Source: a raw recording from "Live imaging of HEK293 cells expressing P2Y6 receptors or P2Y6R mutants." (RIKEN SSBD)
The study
The authors examine redox regulation of internalization of P2Y6, a Gq-coupled receptor for UDP. This series uses human HEK293 cells expressing single cysteine-to-serine mutants, one field per mutant, treated with UDP.

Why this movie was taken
It is the cysteine 77 to serine (C77S) recording, inferred to test the mutant's signalling. One fluorescence channel; the dye is unrecorded, inferred to be a cytosolic calcium indicator, brighter with more calcium (probably Fura-2 at 340 nm, not a ratio), not a receptor label. Which cells carry the receptor is unknown. Left: fluorescence in grey, fixed contrast. Right: same field as dF/F against the mean of frames 8-17, smoothed and background-subtracted: dark grey no change, red +25%, orange +50%, yellow +75%, white +100% or more, blue -35%, light blue -70%, black masked. There are 49 frames, 10 s apart (archive value), 0 to 8 min. UDP dose and timing are unrecorded; addition at about 3 min (frames 18-19) is inferred. No bleaching or motion correction: dye fading reads blue, and movement gives paired red and blue edges. Scale unknown; no wild-type or empty-vector recording is available.

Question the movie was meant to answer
Does fluorescence change in C77S-expressing cells after UDP, and if so when, in which cells and for how long?

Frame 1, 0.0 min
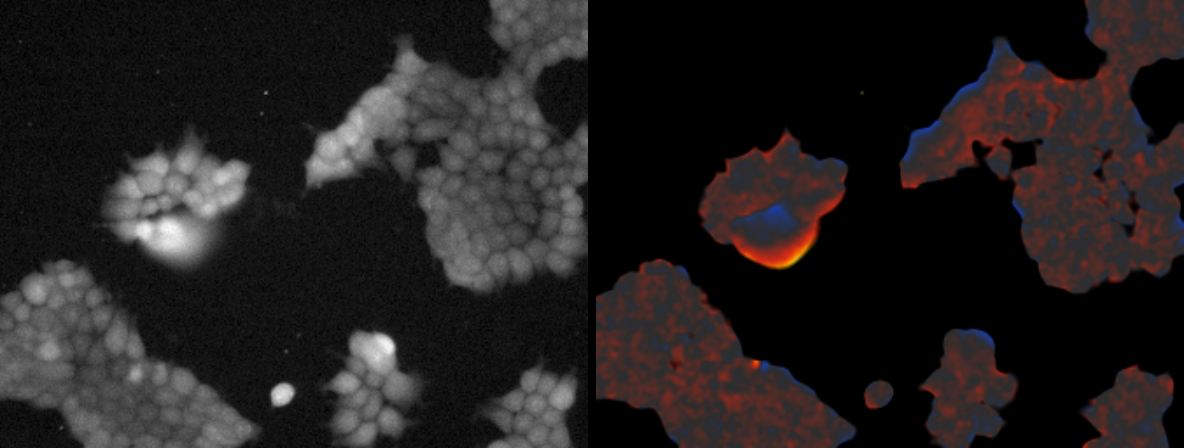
HEK293 cells grow here as adherent epithelial-like islands, set up to report whether P2Y6 carrying serine in place of cysteine 77 can still signal. In P2Y6 as known from other work, UDP binding activates Gq and phospholipase C-β, which makes IP3. IP3 opens receptors on the endoplasmic reticulum and calcium floods the cytosol, then pumps clear it while store-operated entry can prolong the signal. The presumed calcium dye would brighten with that rise. Removing one thiol asks whether this residue is needed for coupling, or could be lost while signalling is kept; the dye does not report internalization itself.

The cells are probably at rest, before UDP. Most islands sit near their own later baseline, with only weak, patchy elevation shared across cells and no single cell flashing, which fits slight dye fading better than calcium spikes. Brighter resting cells in the small clusters and the tapering arm of the large island probably hold more dye or are thicker, since a single-wavelength signal does not give absolute calcium. The strongest apparent change, at a blurred, rounded mass on the isolated cluster, pairs a gain at its outer rim with a loss inside, so those loosely attached cells probably shift before the baseline period rather than signal.

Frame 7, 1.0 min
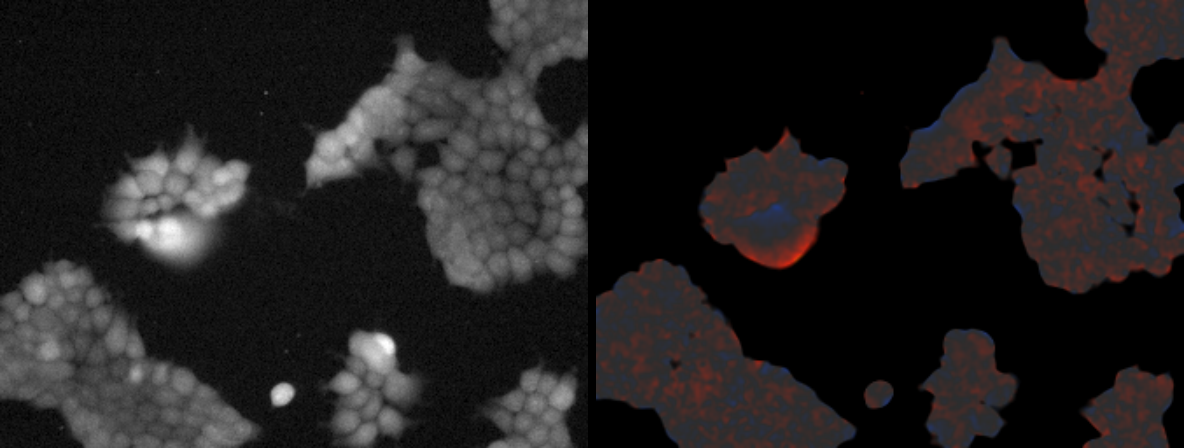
The HEK293 islands stay at rest, with no coordinated calcium rise that would suggest P2Y6-C77S is already active. Their faint, patchy elevation wanes across cells together, from about +2% to +1%, which fits slow dye fading, though a small shared fall in resting calcium would look the same. Convergence is also expected simply because the baseline period is approaching.

One cell at the free margin of the large island has a brief calcium transient of its own. It begins to brighten at 0.5 min (about +10%), peaks near +35% at 0.7 min, is back to about +9% at 0.8 min and is at baseline by 1.0 min. The rise and decay in place, across a patch the size of one cell, fit spontaneous store release followed by pump clearance better than a passing particle. It does not spread to neighbours, and a lone event before any stimulus says nothing about C77S coupling.

The rounded mass on the isolated cluster keeps its gain at the outer rim and loss inside, and both weaken steadily over the minute. This supports slow settling or shape change of loosely attached cells, since a store-release spike would rise sharply and then decay within the cell bodies.

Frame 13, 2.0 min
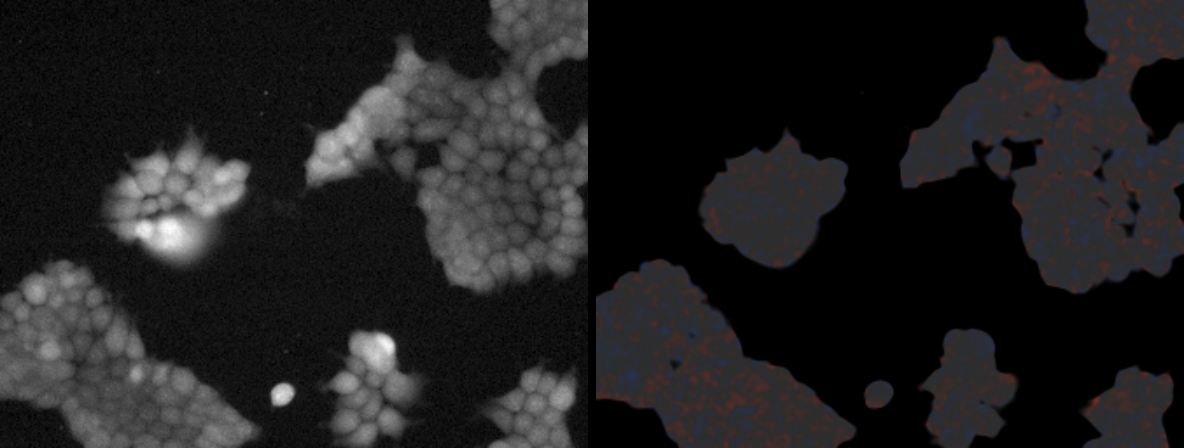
The HEK293 islands remain at rest, with no shared calcium rise that would suggest activation of P2Y6-C77S. The faint elevation across the islands flattens to near zero, but this interval now overlaps the baseline window, so a match is partly built in and cannot prove that resting calcium is steady.

One cell-sized patch near the left edge of the lower-left island brightens weakly at 1.3 min, peaks at only about +8% at 1.5 min, fades at 1.7 min and is gone by 1.8 min, while its neighbours stay flat. Its rise and decay in place over several frames fit a small spontaneous calcium transient, probably brief store release followed by pump clearance, though it is weaker than the one at 0.7 min. Without spread or repetition, it tells us nothing about C77S coupling.

The rounded mass on the isolated cluster loses its rim gain and inner loss by about 1.8 min yet remains bright and blurred. Cells still drifting slowly would also match the baseline here, because the baseline averages this period, so the match does not show that they have stopped moving.

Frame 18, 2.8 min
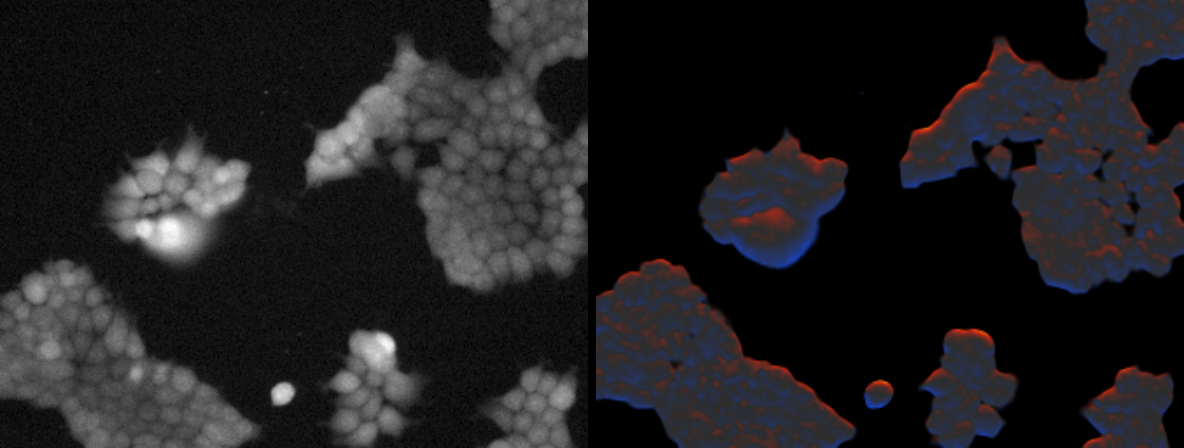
The HEK293 cells still show no coordinated calcium rise, so nothing here indicates that P2Y6-C77S has been activated. Paired gains and losses appear at 2.5 min, almost vanish at 2.7 min and return more strongly at 2.8 min. Even the lone rounded cell and separate islands gain on one side and lose on the other in the same direction, while their interiors show no overall gain. That fits displacement of the whole dish, possibly from handling before UDP addition, rather than calcium release or cells crawling together.

The rounded mass on the isolated cluster also changes on its own: its outer rim dims and its inner part brightens at 2.3 and 2.7 min, when the other islands are nearly in register. This reverses the early pattern because the same slow movement has now carried past its baseline position. Those loosely attached cells are probably still drawing toward the cluster.

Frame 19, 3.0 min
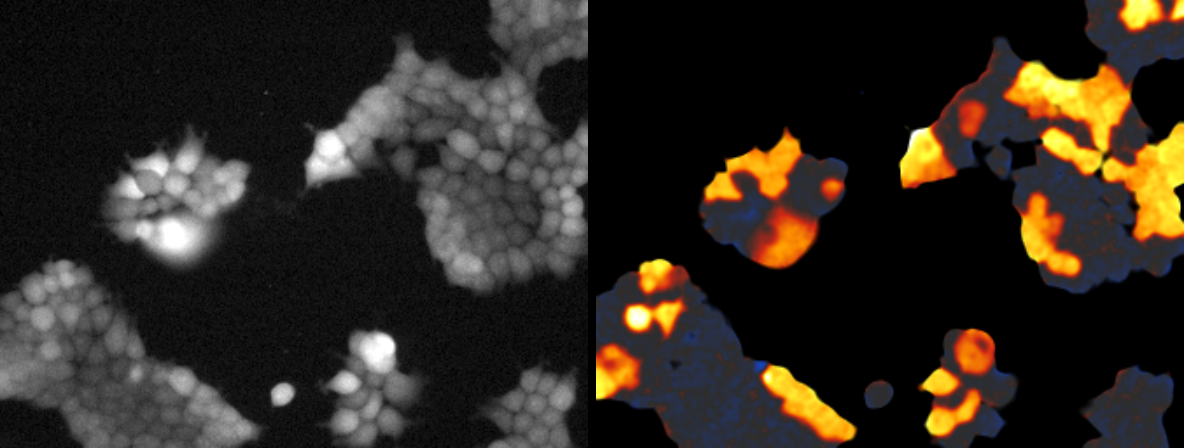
Calcium now rises abruptly in a subset of cells on several separate islands, probably because UDP has arrived and triggered Gq, IP3 and store release. Within one 10 s step about a third of the cell area gains more than 25%, and most responders reach +35 to +70%. One rounded cell in the lower-left island nearly doubles its signal, as does the outer edge of the large island's arm tip, where most of the cell area sits nearer +65%. The gains fill whole cells while the paired edges of the displacement largely disappear, so movement cannot explain them. Near-simultaneous onset across gaps favours a bath-applied stimulus over a wave spreading from one cell.

Responders form contiguous patches that stop sharply at cell borders beside flat neighbours, and the lone rounded cell and the small lower cluster near the edge stay flat. This mosaic probably reflects uneven receptor expression among cells, perhaps sister cells, though gap junctions could also share the signal locally. It suggests that C77S can couple to calcium, but endogenous receptors remain possible without an empty-vector recording.

The rounded mass also brightens broadly, now more like calcium than shifting.

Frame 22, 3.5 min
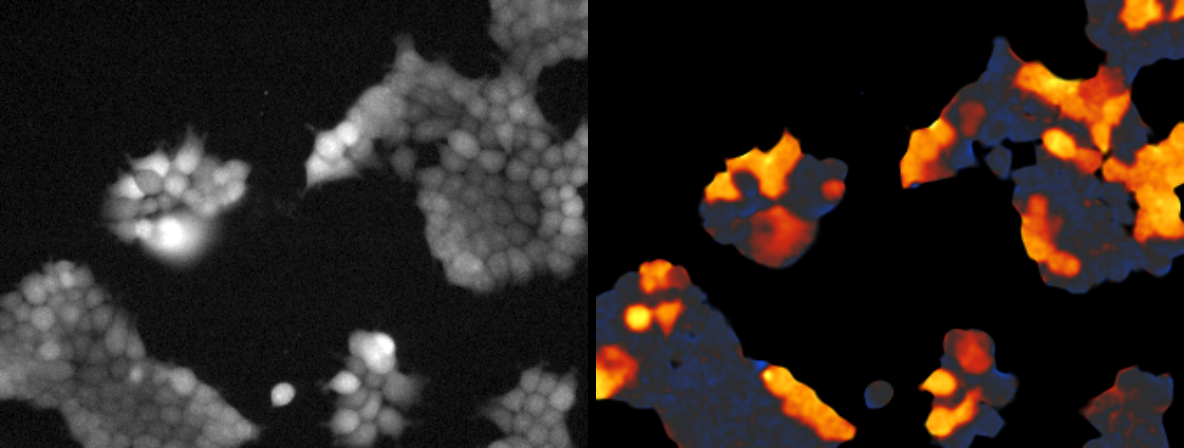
Calcium stays raised in most responders but falls from its first peak, from a median near +55% to about +40%, probably as pumps clear the initial store release while continuing IP3 production or calcium entry holds up the rest. Individual cells now diverge. The patch along the upper border declines, and cells on its inner side return almost to baseline by 3.5 min. The inner side of the right-hand patch, the lower cells of the small central cluster and one cell of the upper corner island instead drop sharply by 3.2-3.3 min and recover by 3.5 min, while the outer right-hand cells stay high. The right-hand cell of the bright inner pair falls from about +65% to +15%, rebounds fully at 3.3 min and falls again. These swings in place suggest calcium oscillations, probably cycles of IP3-receptor opening, inhibition and store refilling, though 10 s sampling may miss faster peaks.

One cell just behind the arm's tip joins late: it is flat at 3.0 min, starts to rise at 3.2 min and reaches about +40% at 3.3 to 3.5 min, perhaps through lower sensitivity or local spread. Most silent neighbours remain flat beside active cells, which weakens gap-junction sharing as the main explanation for the mosaic. The small lower cluster near the edge gains faintly, too little to separate a weak response from drift.

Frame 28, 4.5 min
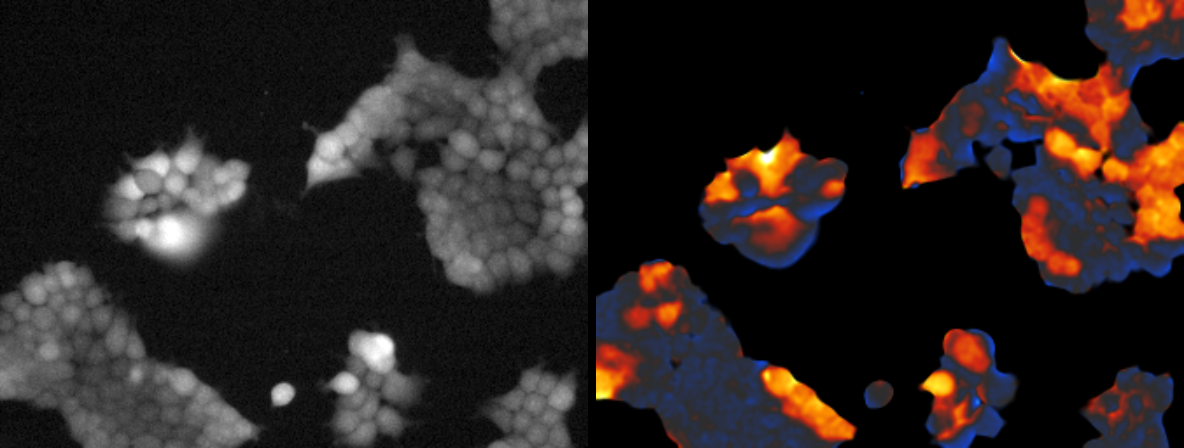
Most responding HEK293 cells now hold a slowly falling calcium plateau, while a subset keeps oscillating, so signalling continues about 90 s after onset. The arm's tip sinks from about +45% to +30%, and one bright cell in the lower-left island dims steadily to below +30%. The left-hand cell of the small central cluster instead holds near +65%, and the far-tip strip of the lower-left island near +40 to +50%. Pumps are probably outpacing a shrinking release in some cells, while IP3 production or store-operated entry sustains others; desensitization could contribute. The late cell behind the arm's tip is already flat at 3.7 min, so its response lasts only about half a minute.

The inner pair's right-hand cell and the one cell adjoining it rise together at 3.8, 4.2 and 4.5 min, with dips between, while the rest of the right-hand patch does not follow. This roughly 20 s rhythm sits at the sampling limit, so the true period may be different. Their shared timing suggests local coupling, and HEK293 cells do carry endogenous connexins 43 and 45 (PMC11346430). A cell in the upper corner island keeps its own beat, peaking at 3.5, 4.0 and 4.5 min. The two lower cells of the central cluster follow a third pattern, one spiking at 3.5 and 4.0 min and the other at 3.5 and 4.2 min. Such independent rhythms, beside flat silent cells, rule out lamp flicker and point to oscillators within single cells.

Growing paired edges indicate renewed drift, and the rounded mass's outer loss and inner gain again fit movement more than calcium.

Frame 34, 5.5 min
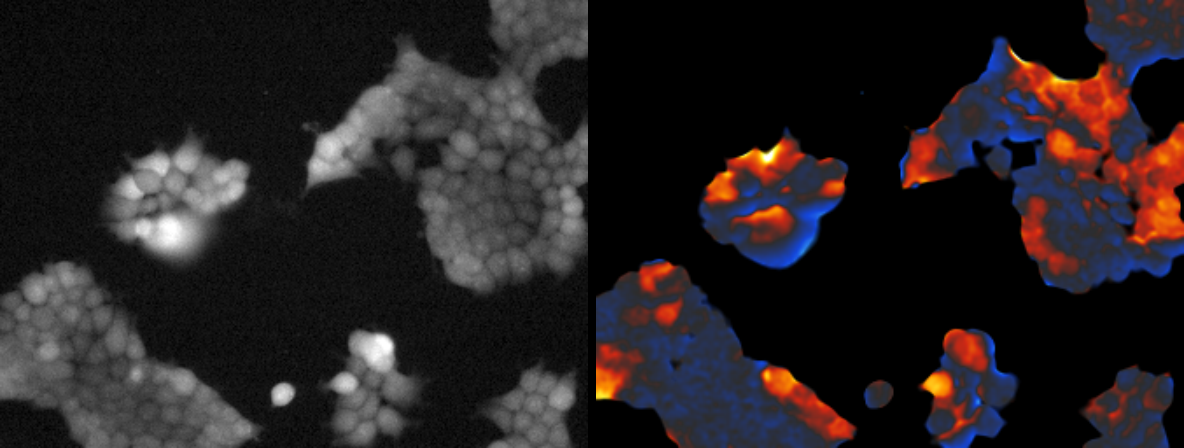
The responding HEK293 cells are now losing their calcium plateau, as clearance outpaces weakening release and entry. The area gaining more than 25% shrinks from about 22% to 10% of the cells. In the upper corner island the steadily raised cells fall from about +25 to +35% almost to baseline, and the oscillating cell gives a last small peak at 5.0 min, 30 s after the one before and lower. The lower-margin strip of the large island and the far-tip strip of the lower-left island also dim, but the tip strip's upper end and the right-hand patch stay clearly raised, and the left-hand cell of the small central cluster still holds about +55%. Silent neighbours darken only slightly, so dye fading explains little of this decline. UDP breakdown, receptor desensitization or falling store content could each contribute; the dye cannot show whether P2Y6-C77S has been internalized.

The inner pair's right-hand cell and the adjoining cell peak together again at 5.0 min, 30 s after their last peak and lower, then do not rebound by 5.5 min. Falling IP3 typically slows such oscillations, although 10 s sampling makes the lengthening tentative, and the corner cell loses amplitude without slowing. The pair's left-hand cell instead declines smoothly, so any coupling is selective.

The rounded mass's outer loss deepens, still fitting movement.

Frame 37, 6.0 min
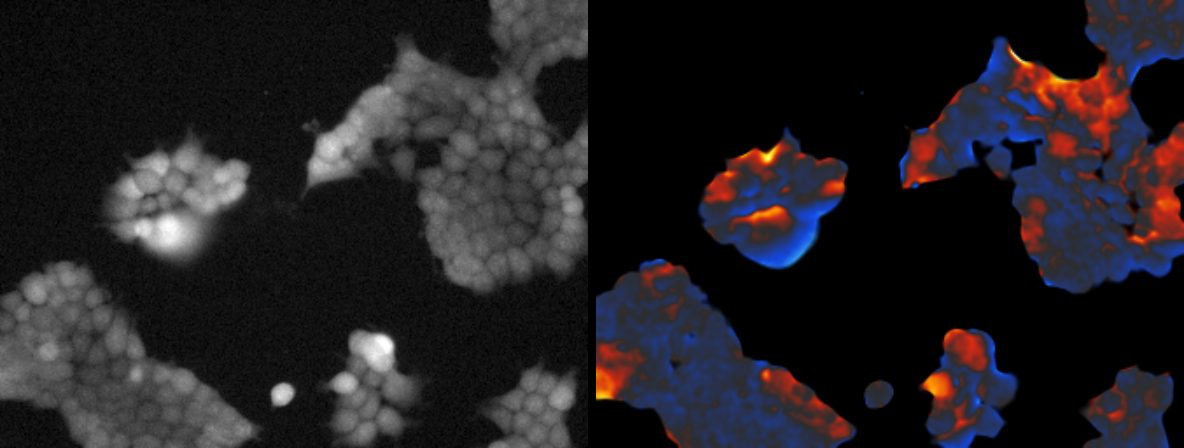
Calcium keeps falling in the responding HEK293 cells, and the oscillations seem to have ended. The inner pair's right-hand cell and its neighbour sink from about +15 to +20% to baseline, with no rebound since the 5.0 min peak, while the left-hand cell slides smoothly from about +40% to +20%. IP3 has probably dropped below the level needed for repeated store release, leaving pumps to clear what remains, though spikes shorter than 10 s would be missed.

Recovery is uneven. The lower-margin strip and the two patches near the top of the lower-left island almost reach baseline, and the right-hand patch fades first on its inner side. The upper-border patch and the outer right-hand cells remain raised at about +20 to +25%, the lower-left island's left edge at about +30%, and the left-hand cell of the small central cluster at about +40%, three minutes after onset. These cells may have more receptor or stronger calcium entry. Each signal shrinks in place without recruiting silent neighbours, so nothing here suggests a spreading wave.

Drift still exaggerates gains along upper and left margins, so the thin bright rims there are poor evidence of persistent calcium.

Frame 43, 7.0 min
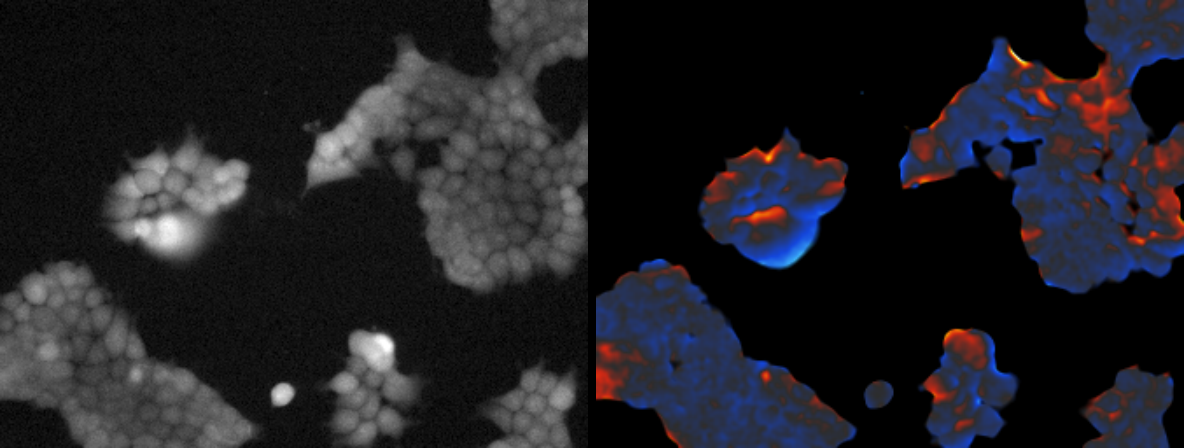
Calcium is returning to rest in most responding HEK293 cells as pumps clear it faster than fading release and entry replace it; the typical responder is now back at its pre-stimulus level. The inner pair's left-hand cell slides to near baseline without a rebound, and its right-hand partner stays quiet, supporting the end of their oscillations. The far-tip strip of the lower-left island flattens apart from a small spot. The left-hand cell of the small central cluster, which had held the strongest plateau, falls from about +40% to below +10%, leaving mainly a drift-exaggerated rim.

One cell on the left margin of the large island brightens slightly at 6.5 to 6.7 min, then fades while the cells above it go flat. It could be a last weak release, but drift at that edge makes this uncertain.

Four minutes after onset, the inner part of the upper-border patch still holds roughly +25%, the lower-left island's left edge about +15 to +20% and the outer right-hand cell bodies about +10%. Silent cells have faded by about 7%, so the true remainders are a little larger. Slow decay over minutes fits weak continuing IP3 production or calcium entry. Gains now increasingly trace cell outlines while interiors flatten, so drift or shape change accounts for a growing share of what remains.

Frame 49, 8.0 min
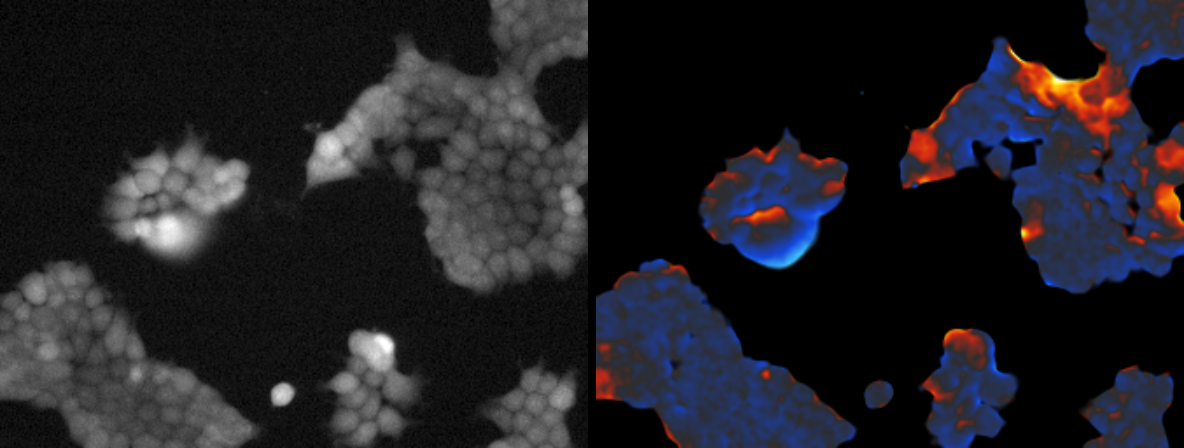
Calcium rises again in a subset of earlier responders on the large island, so UDP-linked signalling has not simply ended there. The inner upper-border cells creep up through 7.5 min and the arm's tip starts to rise then; the left-margin cell and the outer right-hand cells follow by 7.7 to 7.8 min. These gains fill cell bodies without matching losses, so drift cannot explain them. They are smaller than the first response: by 8.0 min only about 3% of the cell area exceeds +25%, against about a third at onset.

Along the upper border, the cells nearest the arm jump from near baseline to about +35% at 7.8 min, then ease to +25% as the adjoining cells reach about +40% at 8.0 min; the brighter rim above them is exaggerated by standing drift. This sequence hints at local spread through gap junctions, but the inner border cells on the far side were already up. The arm's tip, left-margin and right-hand cells lie beyond silent cells yet rise within the same half minute, so a shared cue such as released nucleotide, or simply staggered store release, may explain the pattern better. Meanwhile the lower-left island's left edge stays low and the small central cluster barely changes, which argues against a second field-wide stimulus.

Stores have probably refilled enough for slow, asynchronous renewed release. The recording ends with some cells still climbing, leaving its duration unknown.

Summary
In P2Y6, UDP should activate Gq and phospholipase C-β, and IP3 then releases calcium from the endoplasmic reticulum. Pumps clear it while continued IP3 production and calcium entry can prolong the signal. The HEK293 islands rested until 2.8 min, apart from two single-cell, probably spontaneous transients: about +35% at 0.7 min on the large island's margin and a weak one around 1.5 min in the lower-left island. Whole-field displacement at 2.5-2.8 min may reflect handling; three of four sister-mutant recordings also jump at 2.8 min. At 3.0 min calcium rose within one 10 s step in about a third of the cell area, on several separate islands, mostly by 35-70%, while sharply bordered neighbours stayed flat. The signal sagged into a plateau, with a few cells apparently oscillating at 20-40 s intervals until 5.0 min. By 6.0-7.0 min most responders were near baseline, but inner upper-border cells stayed raised. From about 7.5 min several earlier responders on the large island rose again, reaching about +40% along the upper border at 8.0 min. Drift complicated late edge signals, and the rounded mass's slow changes mostly fitted movement.

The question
The movie answers this partly. Fluorescence rises abruptly at 3.0 min and remains patchily strong at 3.5 min, after the flat interiors at 2.8 min. Responders lie on both large islands, the isolated and central clusters and the upper corner island; the lone rounded cell and most neighbours show no clear response. Most signals last 2-4 min, while a few cells remain raised or rise again by 8.0 min, so their full duration is unknown. Four other single-cysteine mutants recorded the same way (C52S, C148S, C159S, C220S) also respond by the 3.0 min frame in a mosaic of cells, so timing and patchiness are not special to C77S, and its response is not obviously weaker than theirs. This suggests that C77S can still signal to calcium. It cannot prove it or measure any deficit, because UDP timing, dye and receptor-bearing cells are inferred or unknown, each mutant has one field, and no empty-vector or wild-type recording is available.

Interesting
1. Responders form contiguous patches beside silent cells. Uneven receptor expression, perhaps among sister cells, is likely; the mosaic is clear but its cause is not. A tagged receptor would show whether expression predicts response, and a carbachol or ATP control would show whether silent cells can release calcium.

2. Oscillating cells keep separate rhythms. The inner pair's right-hand cell peaks with the one adjoining cell from 3.8 to 5.0 min, while its left-hand cell declines smoothly; a cell in the upper corner island peaks every 30 s from 3.0 to 5.0 min; and two touching cells of the central cluster fall out of step. Local gap-junction coupling could explain the matched cells, since HEK293 cells carry endogenous connexins 43 and 45 (PMC11346430), with low to moderate confidence because 10 s sampling may alias the rhythm. Faster ratiometric imaging, with and without a gap-junction blocker, would test it.

3. Calcium rises again after 7.5 min in several separate patches of the large island, while other islands fade or barely change, and none of the four other mutant fields shows a comparable late rise. Store refilling, calcium entry or released nucleotide could drive it. I am fairly confident of the rise but not of spread, nor that it is due to the mutation. Longer recordings with calcium removal, apyrase or gap-junction blockade would separate these; apyrase also degrades UDP, so it should be added after washing UDP out.

